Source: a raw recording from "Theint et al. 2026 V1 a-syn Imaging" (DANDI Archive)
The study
Lewy body dementias involve alpha-synuclein aggregates in cortical neurons and impaired visual perception. The authors inject primary visual cortex (V1) of Thy1-jRGECO1a mice with alpha-synuclein pre-formed fibrils, which seed aggregates, or a control solution, and image the awake mice through a cranial window over the following months.

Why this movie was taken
It is one of many recordings made to compare spontaneous and visually evoked activity; it was not chosen for what it shows and may be uneventful. The mouse is awake, head-fixed, facing a black screen, 3 months after injection; which injection is not stated. The field is in upper layers of V1. jRGECO1a, a red calcium indicator, brightens in neurons and their processes when they fire; it does not report aggregates. Left: fluorescence at fixed contrast. Right: same field, dF/F against each pixel's 30th percentile in this clip, 0% black to +60% white; faint flickering grain is photon noise. The clip is 59.6 s of a longer recording, 150 frames, 0.4 s apart, each averaging four raw frames (10 Hz). Pixels are 1.1 µm. Frames are rigidly aligned; motion in depth and bleaching are uncorrected. The picture may be rotated or mirrored.

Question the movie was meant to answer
Without a visual stimulus, which cells or processes in this field are active, how often, and are they active together or separately?

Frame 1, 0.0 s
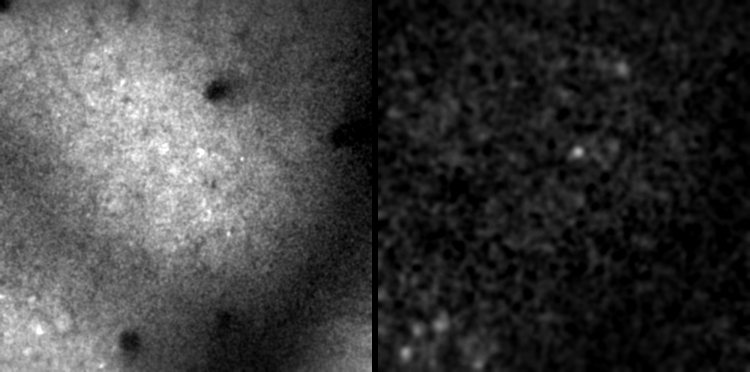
The field is upper-layer V1 of an awake mouse, where pyramidal neurons lie in a dense felt of dendrites and axons, their own and probably those of deeper pyramidal cells. In Thy1-jRGECO1a mice the indicator is expressed mostly in projection neurons, so inhibitory cells and glia are largely silent here even when they shape the activity (PMC6181368). A spike opens voltage-gated calcium channels; calcium binds jRGECO1a, which brightens quickly and in these lines loses half its signal in only 0.1 to 0.2 s (PMC6181368). A brief burst may therefore show in one 0.4 s sample, and a longer signal implies repeated spiking. With only a black screen, firing must come from recurrent cortical input, thalamic drive and arousal or movement signals. The clip asks whether that firing is sparse or shared; it cannot show whether synuclein aggregates are present.

At this moment few cells are active. One compact spot, small enough for a soma or a thick process cut across, is clearly above its baseline in the main bright patch, and a fainter one lies nearer the upper edge. Several more are raised together in the second bright patch, across a dim band, hinting at local co-activity, though one frame cannot establish it. The neuropil is only mildly raised. The round dark gaps are probably blood vessels, and the dim bands probably shadows of surface vessels, so silence there is weak evidence.

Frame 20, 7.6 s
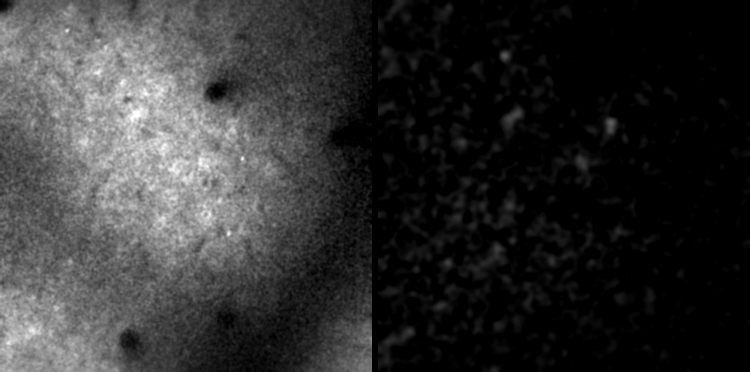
The network fires sparsely, with activity passing among single cells, and the strongest signal belongs to one soma at the field's margin. The spot that led at the start and the group in the second bright patch fall to a weak level by 0.4 s, as expected when brief spiking stops and this fast indicator clears. Different sites then take over almost sample by sample: a compact one in the main patch at 0.8 s, and a soma in the second patch at 2.8 s, about 45% above baseline and only faintly raised either side of it.

At 4.4 s the marginal soma rises to nearly 80% above baseline and is close to it again by 5.2 s, which fits a burst. A second site in the main patch peaks in the same sample, so two distant cells overlap by shared drive or chance. From 6.0 to 7.6 s only weak, scattered sites are raised.

The neuropil also rises and falls by a few percent across the field, mildly high near 3 s and low at 5.2 and 7.2 s. Neuropil sums calcium in many axons and dendrites, so these swings probably reflect shared input weaker than the somatic bursts.

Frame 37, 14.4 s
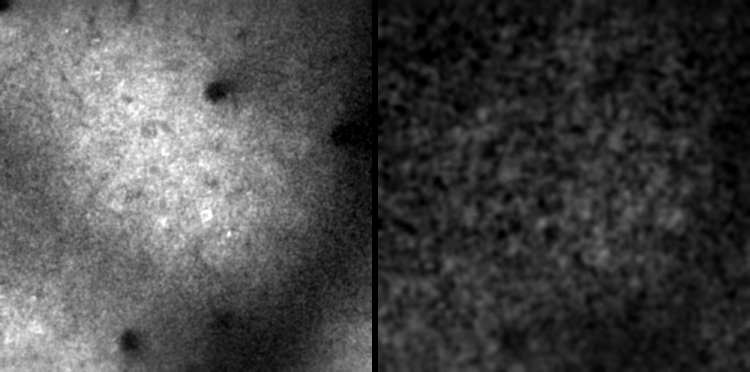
The network moves from isolated firing into a sustained shared episode, in which several neurons stay active together for about two seconds. A cell just below the large vessel flashes strongly at 8.0 s for one sample. A soma in the upper main patch has already begun to rise then, and by 8.8 s it is joined by a cell beside the large vessel and one lower in the main patch. All three remain raised through 10.4 to 10.8 s, the vessel cell reaching about 85% above baseline. A second-patch soma and a neighbour of the upper soma join near 9.6 s. Since jRGECO1a here loses half its signal within 0.2 s, plateaus this long imply continued spiking rather than slow decay.

Nearly all subside by 11.2 s, when weaker sites replace them. The overlapping onsets and common end suggest shared recurrent or arousal drive. Fine tissue structure changes slightly at 10.0 to 10.8 s, so a small brain movement may accompany the episode and exaggerate its peak.

At 12.0 s the neuropil dips by about 14% across the field, perhaps a brief lull, although movement is hard to exclude so soon afterwards. Firing resumes at 13.2 s in the vessel cell and at 13.6 s in three separate sites. The diffuse lift at 14.4 s, without bright cells, looks like shared neuropil activity.

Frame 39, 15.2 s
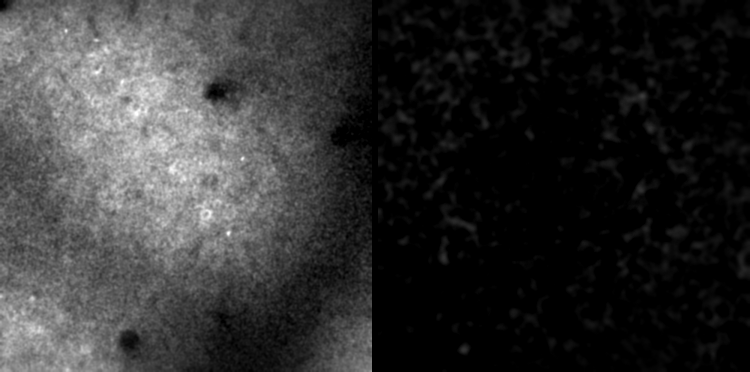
The network's shared background activity collapses within 0.4 s, while little focal firing stands out. At 14.8 s two small, close sites in the upper main patch, one already weakly raised at 14.4 s, form an elongated spot that is nearly gone by 15.2 s. It could be a brief burst in neighbouring somata or in one neuron and its dendrite, since this indicator clears that fast.

Across the same samples the neuropil goes from several percent above its usual level to about 6 to 8% below it over most of the main and second patches. The same somata, paired dark profiles and tiny bright puncta remain in place, so a change of focus is not apparent. The likelier reading is that many axons and dendrites fall quiet together as a common input stops, which is plausible because neuropil in mouse V1 is known to fluctuate coherently over at least 200 µm (PMC5519560). The faint branched strand left above baseline may be a neurite that stays active, but it is weak evidence.

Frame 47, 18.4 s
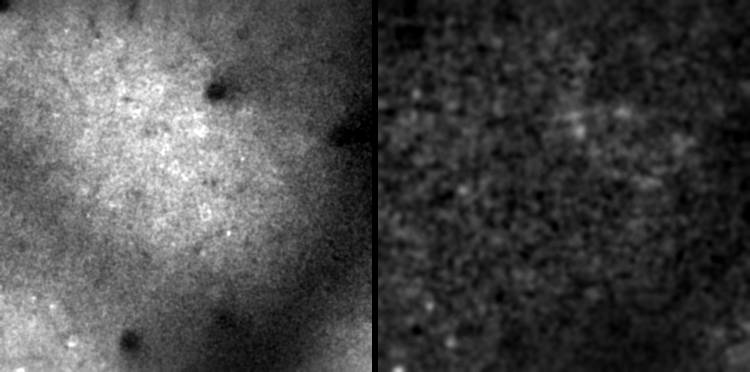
The network goes from about two seconds of low background activity to a small episode shared among a few sites and the neuropil around them. From 15.6 to 17.2 s most of the main patch stays at or below baseline, but firing does not stop: at 16.0 s the cell beside the large vessel and two weaker sites in the main patch brighten for one sample as the neuropil briefly recovers.

By 18.0 s the neuropil is rising across much of the field and one compact soma in the second bright patch is clearly active. At 18.4 s that soma is still raised while neighbours join it, and two spots brighten near the large vessel amid a local haze, probably firing somata or dendrites with active neuropil around them.

The ring-shaped cell, a soma whose nucleus excludes indicator, and the small dark vessels nearby keep their outlines throughout, so the diffuse lift is probably real neuropil activity rather than refocusing. Focal rises at slightly different times on top of a broad lift fit loose recruitment by recurrent input or arousal.

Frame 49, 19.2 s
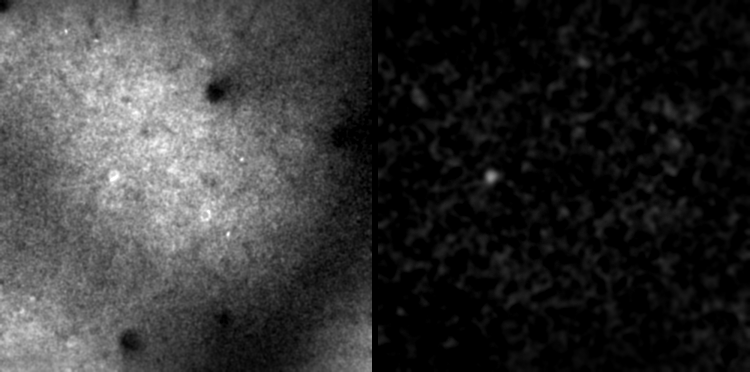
The shared episode ends within 0.4 s, leaving two separate cells as the main signs of firing. By 18.8 s the sites near the large vessel have largely lost their rise and the diffuse neuropil lift has fallen back. At the same moment one compact site in the main patch and another in the second bright patch stand out. The first is just as strong at 19.2 s, while the second is back near baseline, so a shared onset does not become shared, sustained activity.

The lasting site looks like a small soma, with a bright rim around a darker centre, and probably spiked repeatedly across both samples. The other probably fired one short burst: a near-complete loss in 0.4 s is what jRGECO1a gives in these mice, where its signal halves in 0.1 to 0.2 s (PMC6181368). The neuropil drops together with the first group of sites, which suggests that a brief common input has ended.

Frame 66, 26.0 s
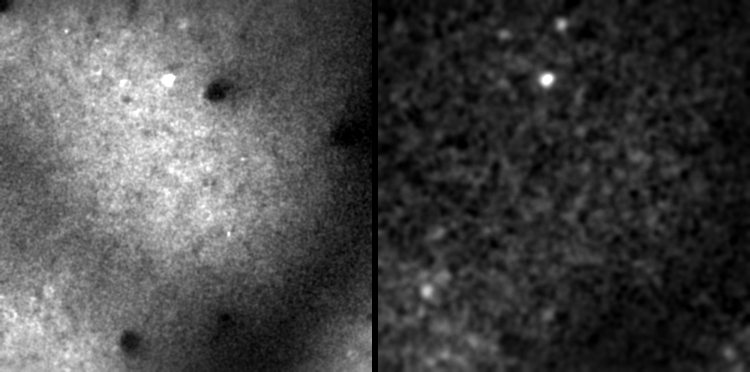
The network resumes sparse firing, with strong activity passing from cell to cell every second or so. As the earlier soma fades, a cell below the large vessel peaks at 19.6 s and one in the main patch, about 60% above baseline, at 20.0 s. At 21.2 s several cells are raised together, including the upper soma, the cell beside the vessel and a strong one near the dim band. The soma in the second bright patch follows and stays on a plateau from 21.6 to 22.4 s, then weaker until 23.6 s, which implies repeated spikes because the indicator would otherwise have cleared within a sample.

By 23.6 s a different cell in the main patch is far brighter. The neuropil then dips across nearly the whole field, to about 20% below its usual level at 24.4 s, and no strong cell fires until it has recovered. Somata, small vessels and bright puncta keep their appearance meanwhile, so this is probably a shared lull in activity rather than lost focus.

At 25.6 to 26.0 s a compact cell next to the large vessel leads, while a site near the field's edge and a new one in the second patch are active in the same sample. Overlap without one shared peak supports loose recruitment by recurrent input or arousal.

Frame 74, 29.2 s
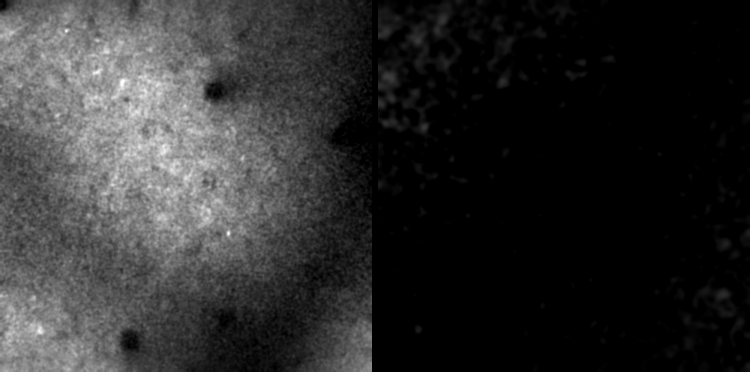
The network passes from separate bursts to one broad rise and then a sudden lull. The cell next to the large vessel is fading at 26.4 s and near baseline by 26.8 s, then fires again at 27.2 to 27.6 s, so it bursts twice rather than trailing off. A cell below the same vessel has a strong one-sample burst at 26.8 s.

At 28.4 s a soma at the field's margin becomes the brightest in the field, about 75% above baseline, with a close neighbour raised beside it and weaker sites across the main patch. The neuropil is about 5 to 12% above its usual level in the same sample, so cells and background share this moment, probably through common recurrent or arousal input. All fade by 28.8 s, at a speed that fits this fast indicator.

By 29.2 s the neuropil has swung to about 10% below its usual level over most of the field, least at one side. The tissue's fine structure is unchanged, so this is probably a brief shared drop in axonal and dendritic activity.

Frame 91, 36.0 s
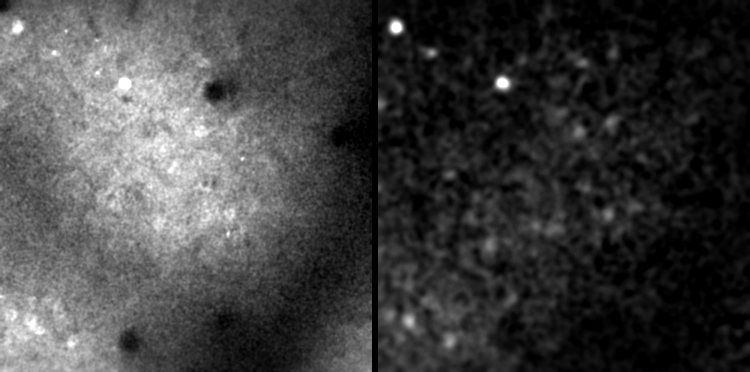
The network passes through several seconds of mostly single-cell firing and then enters a stronger episode led by two separate neurons. At 30.0 to 30.4 s one site at the field's edge is strongly active, and at 30.8 s, as it ends, a ring-shaped soma nearby flares to about 70% above baseline for a single sample. At 32.8 to 33.6 s a few sites in both patches rise modestly with the neuropil. The neuropil then dips across the field at 34.4 s, when almost no cell is active.

As it recovers, a soma near the field's corner fires strongly at 35.6 s, and a second, the upper main-patch soma, is only weakly raised. By 36.0 s both are far above baseline, so the corner cell leads by about 0.4 s. Weaker sites accompany them in both patches, with some neuropil lift toward the second. Shared recurrent or arousal drive is plausible for the overlap; so is chance. Both cells keep their place and the surrounding structure does not change, so refocusing is an unlikely cause.

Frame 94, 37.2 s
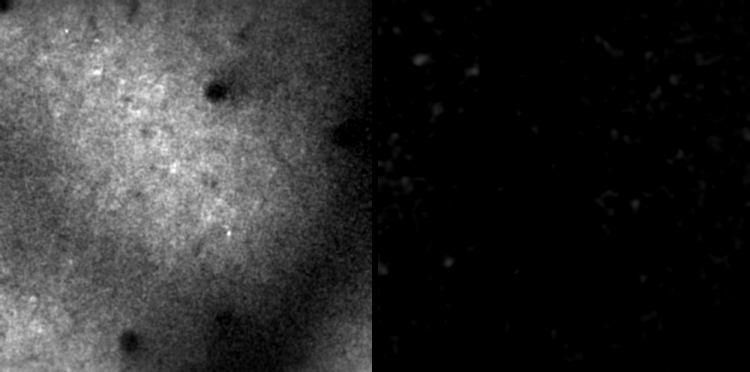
The episode breaks up within about a second, and the activity moves briefly to other cells before the whole field falls quiet. Both strong somata have lost about half their signal by 36.4 s and are near baseline by 36.8 s. Short bursts ending together would give this, since jRGECO1a in these mice clears within a sample or two.

As they fade, two adjacent sites near the large vessel rise at 36.4 s, one already weakly raised at 36.0 s; they may be neighbouring somata or parts of one neuron. Only a faint trace remains at 36.8 s, when different sites in the upper main patch and at the field's margin reach their own peak. This turnover fits loose recruitment rather than a synchronous volley.

At 37.2 s the neuropil drops to about 5 to 10% below its usual level nearly everywhere while nucleus-sized profiles and bright puncta persist, so the field probably enters a shared lull, with cells and background quiet together.

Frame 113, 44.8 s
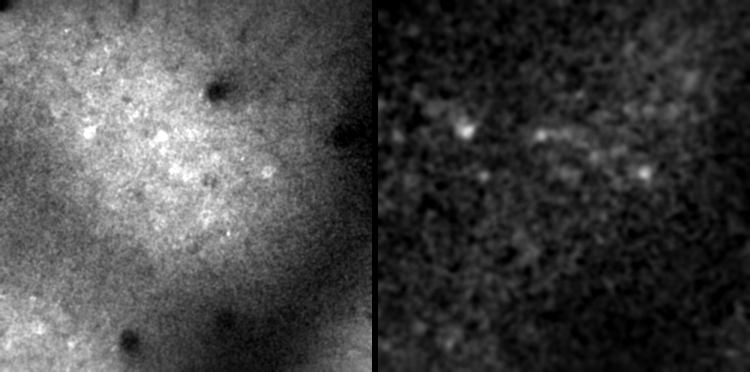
The network passes through a run of brief field-wide lulls and then builds into a wider episode, with single cells taking turns before several overlap. The neuropil falls to 14 to 20% below its usual level at 37.6, 40.0 and 41.6 s and recovers within about a second each time. Firing between the lulls is sparse: two small sites in the upper main patch at 39.6 s, and the cell beside the large vessel at 40.8 s, gone by 41.6 s. Somata, small vessels and puncta look the same in and out of the dips, so these are probably pauses in shared input.

At 43.2 s the second-patch soma starts a longer response, peaks at 43.6 s near 50 to 60% above baseline and is still weakly raised at 44.8 s, which implies repeated spikes. By then three sites across the main patch are raised together, the outer two resembling somata. From the middle one a faint strand runs toward the third. It could be a dendrite carrying calcium from back-propagating spikes, or a chance row of active neuropil. The neuropil rises in the same samples, so a shared recurrent or arousal drive is plausible.

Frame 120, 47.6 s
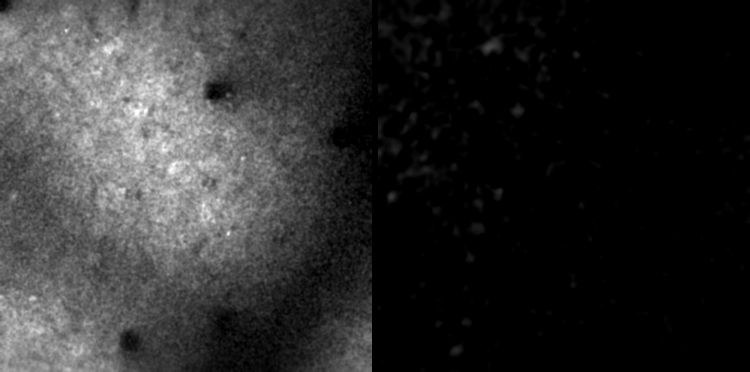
The network lets the shared episode run down unevenly, then returns to brief firing at single sites. Of the three sites active together, the outer two lose much of their signal by 45.2 s, while the middle one stays weakly raised through 45.6 s. Because the indicator clears faster than that, the middle cell probably kept spiking. A compact site at the edge of the second bright patch rises only at 45.2 s. A cell below the large vessel and one near the field's corner follow at 46.0 s, while another in the upper main patch is raised from 46.0 to 46.4 s. The corner cell rises again at 46.8 s. This looks like turnover among cells rather than synchrony.

The strand vanishes with the surrounding haze by 45.2 s. Thin dendrites can clear calcium faster than somata, but the joint loss makes a dendrite less certain than active neuropil.

A diffuse lift at 46.8 s, without strong somata, is probably neuropil input. By 47.6 s it has turned into a drop of about 10% over most of the field, with the tissue's structure unchanged, so a shared fall in activity is likelier than a change of focus.

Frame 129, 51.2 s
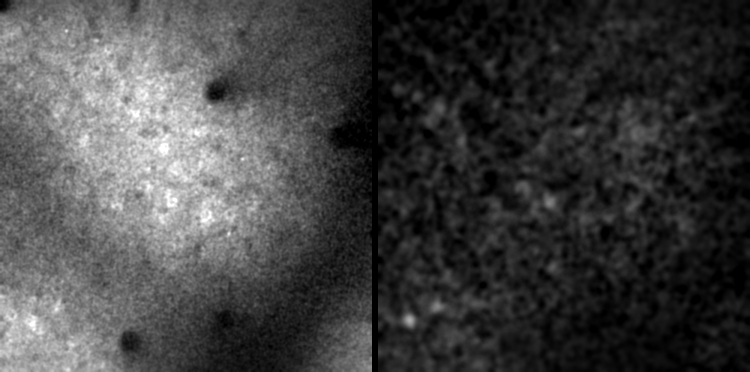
The network keeps handing strong firing from one cell to another, even while the shared background is low. A site in the upper main patch, faintly raised at 47.6 s, flares at 48.0 s while the neuropil lies about 15% below its usual level, and leaves only a weak trace by 48.8 s. A burst is likely, and it shows that a single cell can fire while most of the network is quiet. At 48.4 and 48.8 s a few small sites elsewhere in the main patch are modestly raised.

As the background recovers, a soma below the large vessel fires strongly at 49.2 s, about 50% above baseline. The second-patch soma, just starting then, peaks at 49.6 s and fades through 50.0 s. Another cell below the vessel leads at 50.0 s and is dimmer but still raised at 50.4 s. Each signal lasts one or two samples, as expected from short bursts, and the peaks follow one another rather than coincide. By 51.2 s two sites in the second patch are active, with a weak pair in the main patch and a mild neuropil lift, so only loose recruitment is supported.

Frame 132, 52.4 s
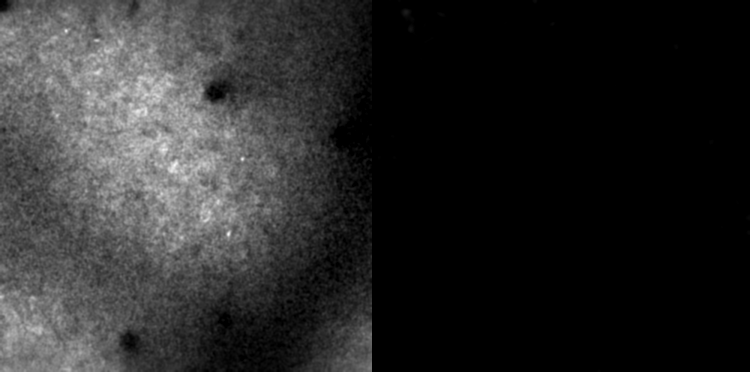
The network's weak firing dies away, and then the whole population falls into a brief lull. The two active sites in the second bright patch and the pair in the main patch are near baseline by 51.6 s, when only a few faint sites elsewhere replace them, as expected when short bursts end under this fast indicator.

At 52.0 s a small soma below the large vessel stands out for one sample while the neuropil around it is already falling. It probably fired a short burst just as its neighbours went quiet.

The fall covers most of the field at 52.0 s, reaches the margin farthest from the vessel last, and by 52.4 s leaves the neuropil about 15% below its usual level. Somata, small dark vessels and tiny bright puncta persist, and puncta keep their brightness while the neuropil around them dims. Lost focus or weaker illumination should have affected them too, so a shared, quickly spreading drop in axonal and dendritic calcium is the likelier cause. A small shift in depth cannot be excluded.

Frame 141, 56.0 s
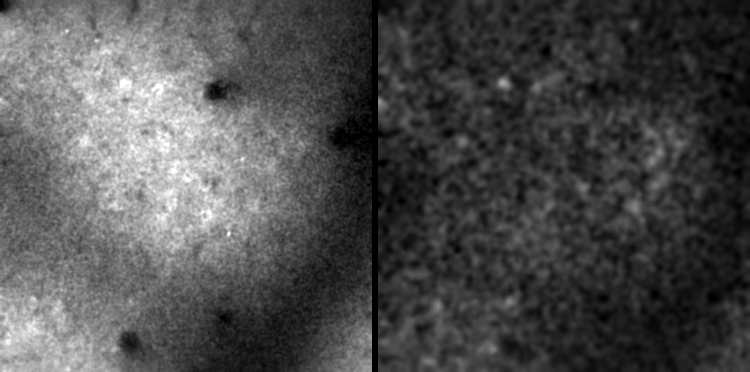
The network recovers from the lull within about a second and is again firing at a few sites at a time. The first strong cell is the soma near the field's corner, nearly 60% above baseline at 53.2 s and fading at 53.6 s. Three close sites in the second bright patch are then raised together, and one of them peaks at 54.0 s. They are gone by 54.4 s, when two neighbours in the lower main patch are modestly raised.

Some signals last longer. A cell near the upper edge stays raised from 54.4 to 55.6 s, and two different sites in the second patch and its border from 54.8 to 55.2 s. With an indicator that halves in 0.1 to 0.2 s, these plateaus imply repeated spiking. Two ring-shaped somata in the upper main patch differ in timing: one is raised at 54.4 s, and its neighbour climbs from 55.6 to 56.0 s.

No field-wide dip interrupts this stretch, so local groups probably share input briefly without recruiting every cell. The broad lift at 56.0 s is probably neuropil activity beginning to rise across the field.

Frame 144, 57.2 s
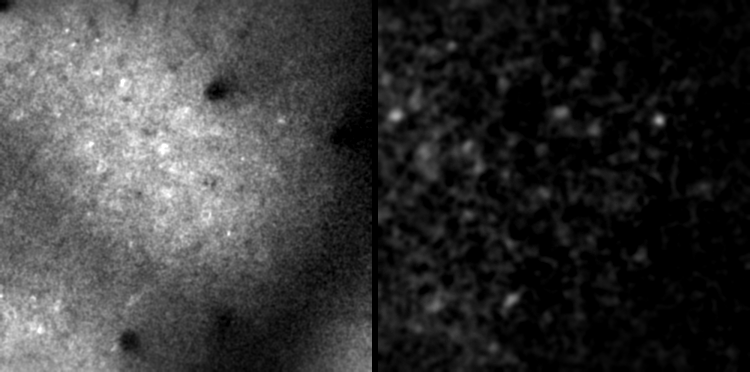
The network enters its clearest shared episode since the one near 10 s: several separated neurons overlap for about a second while the neuropil rises across the field. The neuropil is roughly 7 to 16% above its usual level at 56.4 s. The upper soma already raised at 56.0 s peaks at 56.4 s, dims by 56.8 s and is nearly at baseline by 57.2 s. At 56.4 s an elongated site in the second bright patch, a cell at the field's margin and sites around the large vessel join it.

The second-patch site has largely faded by 56.8 s, just as the marginal cell peaks near 80% above baseline, a bright ring with a short curved strand, possibly its dendrite. One compact site between the vessels stays raised from 56.4 to 57.2 s although the neuropil lift has gone by then. The indicator would have cleared within a sample, so that cell is probably spiking repeatedly. The near-common onset together with the neuropil suggests shared recurrent or arousal drive, while the differing durations suggest that each cell's own inputs set how long it fires.

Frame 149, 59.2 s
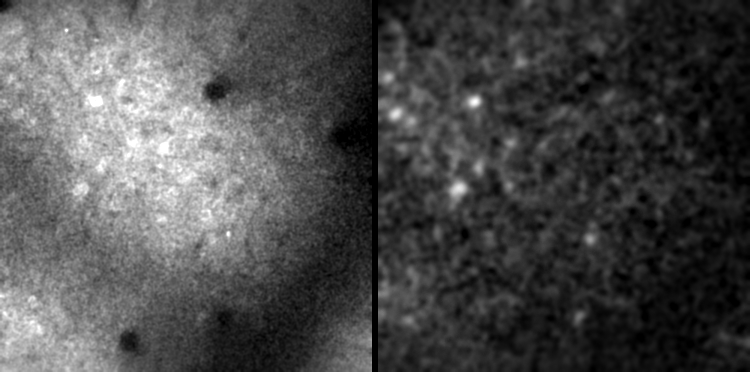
The network lets the shared episode fade, passes through single-cell bursts, and then recruits another group. A cell at the upper margin is strong at 57.6 s and decays over the next second. The site between the vessels remains raised, unevenly, through 58.4 s; about two seconds of signal in so fast an indicator implies repeated bursts rather than one slow decay. A compact site beside the ring-shaped soma in the lower main patch flares at 58.0 s, is weaker at 58.4 s and is gone by 58.8 s. At 58.4 s the neuropil dips about 5% across the field, so these two cells fire against a quieter background.

At 59.2 s two soma-sized sites, neither strong 0.4 s earlier, brighten sharply on the main patch's side away from the large vessel. A site at the nearby margin, raised at 57.2 s and then quiet, is active again. The neuropil rises with them, as in the episode at 56.4 s, so shared recurrent or arousal drive is plausible. The cells and their background rise together, but the cells remain a small, changing minority.

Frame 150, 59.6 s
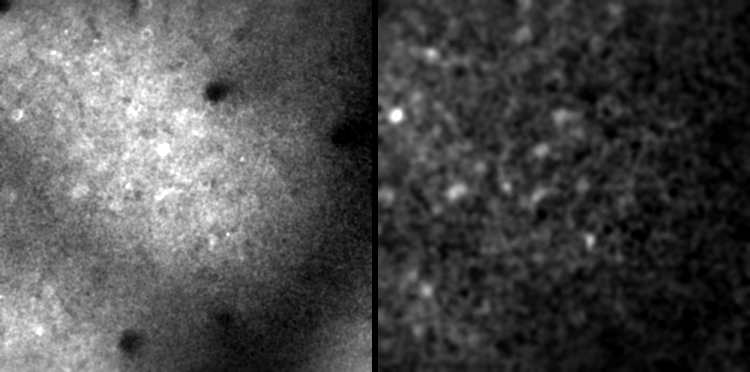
The group that brightened together separates within 0.4 s, so the neurons shared an onset but not a time course. The marginal cell, already raised at 59.2 s, becomes the strongest in the field at about 80% above baseline and shows as a ring-shaped soma, so it is probably still spiking. Of the two strong somata, the lower is dimmer but still raised, which suggests a few further spikes, whereas the upper is back near baseline. A drop that complete is what this fast indicator gives when a short burst ends.

Other sites join, including one near the upper margin, one in the second bright patch and a short elongated process, perhaps a dendrite, in the main patch. The neuropil stays high across the field, so the shared rise continues while its members change. The clip ends in this loosely shared episode, with the marginal cell's decay unseen.

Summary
Excitatory neurons in upper V1 fire in brief bursts, probably driven by recurrent input and arousal because the screen is black. Calcium enters with each burst and jRGECO1a brightens, then halves in about 0.1 to 0.2 s in these mouse lines (PMC6181368), so a short burst fills one 0.4 s sample and a longer signal implies repeated spikes. Firing was sparse, but cells and neuropil were not independent. Looser single-cell turnover was broken by shared episodes, most clearly at 8.8–10.8, 36.0, 56.4–57.2 and 59.2–59.6 s. In the first, several cells stayed active for about two seconds and subsided together. The neuropil rose and fell across the whole field, with brief dips of about 12 to 20% at 12.0, 24.4, 34.4, 37.6, 40.0, 41.6, 48.0 and 52.4 s. Tiny static puncta kept their brightness and the tissue its fine structure through these dips, so they are probably real lulls in shared activity rather than lost focus, although a small shift in depth cannot be excluded. The clip ended with a marginal ring-shaped soma still bright.

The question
The movie answers this in large part. Without a stimulus, a few soma-sized sites and occasional process-like ones are active at a time, many resembling pyramidal somata. Most strong events last 0.8 s or less, and a few about 2 s or longer. Most sites were seen active only once or twice in the minute, but some recurred: one soma in the second patch at least seven times (for example 2.8, 21.6, 43.6 and 49.6 s), the cell beside the large vessel about five, the upper main-patch soma and the corner soma about four each, and the marginal cell three. Activity is mostly separate in detail, yet overlaps more than chance: up to 8 or 9 of the 69 most active sites were raised in one sample, and the spread of the count exceeded that of time-shifted traces. More sites were active when the neuropil was high, and almost none during its dips. The neuropil itself was strongly synchronous, with correlations of about 0.8 to 0.95 across the field. Similar coherence is known in mouse V1 (PMC5519560). Only 10.0–10.8 s showed a slight change in tissue structure, so movement may have exaggerated that peak.

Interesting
1. Close sites were raised together in the second patch at 0.0 and 53.6 s. They may be neighbouring neurons sharing input, or branches of one cell. My confidence is low to moderate. Volumetric imaging with a calcium-insensitive reference label, and correlations tested against distance and shuffled data, would separate these.

2. The neuropil falls and recovers across the field within about a second, and few cells fire meanwhile. Similar dips, with stable puncta, occur in another recording from the same mouse. They could be pauses in thalamic or long-range input, or changes of arousal. My confidence that they reflect calcium is moderate, and in any cause low. Episodes did not follow the dips more often than chance. Field potential, pupil, face and running recordings, plus the reference label, would test this.

3. A few tiny puncta stay bright from 0.0 to 59.6 s, even as the tissue dims at 52.4 s. They could be lipofuscin or indicator held in lysosomes, which is known for jRGECO1a, including Thy1 lines (PMC4846379, PMC6181368). Their persistence is fairly certain, their identity not. Emission spectra and lysosome staining, with phospho-synuclein staining to check for any relation to aggregates, would help.

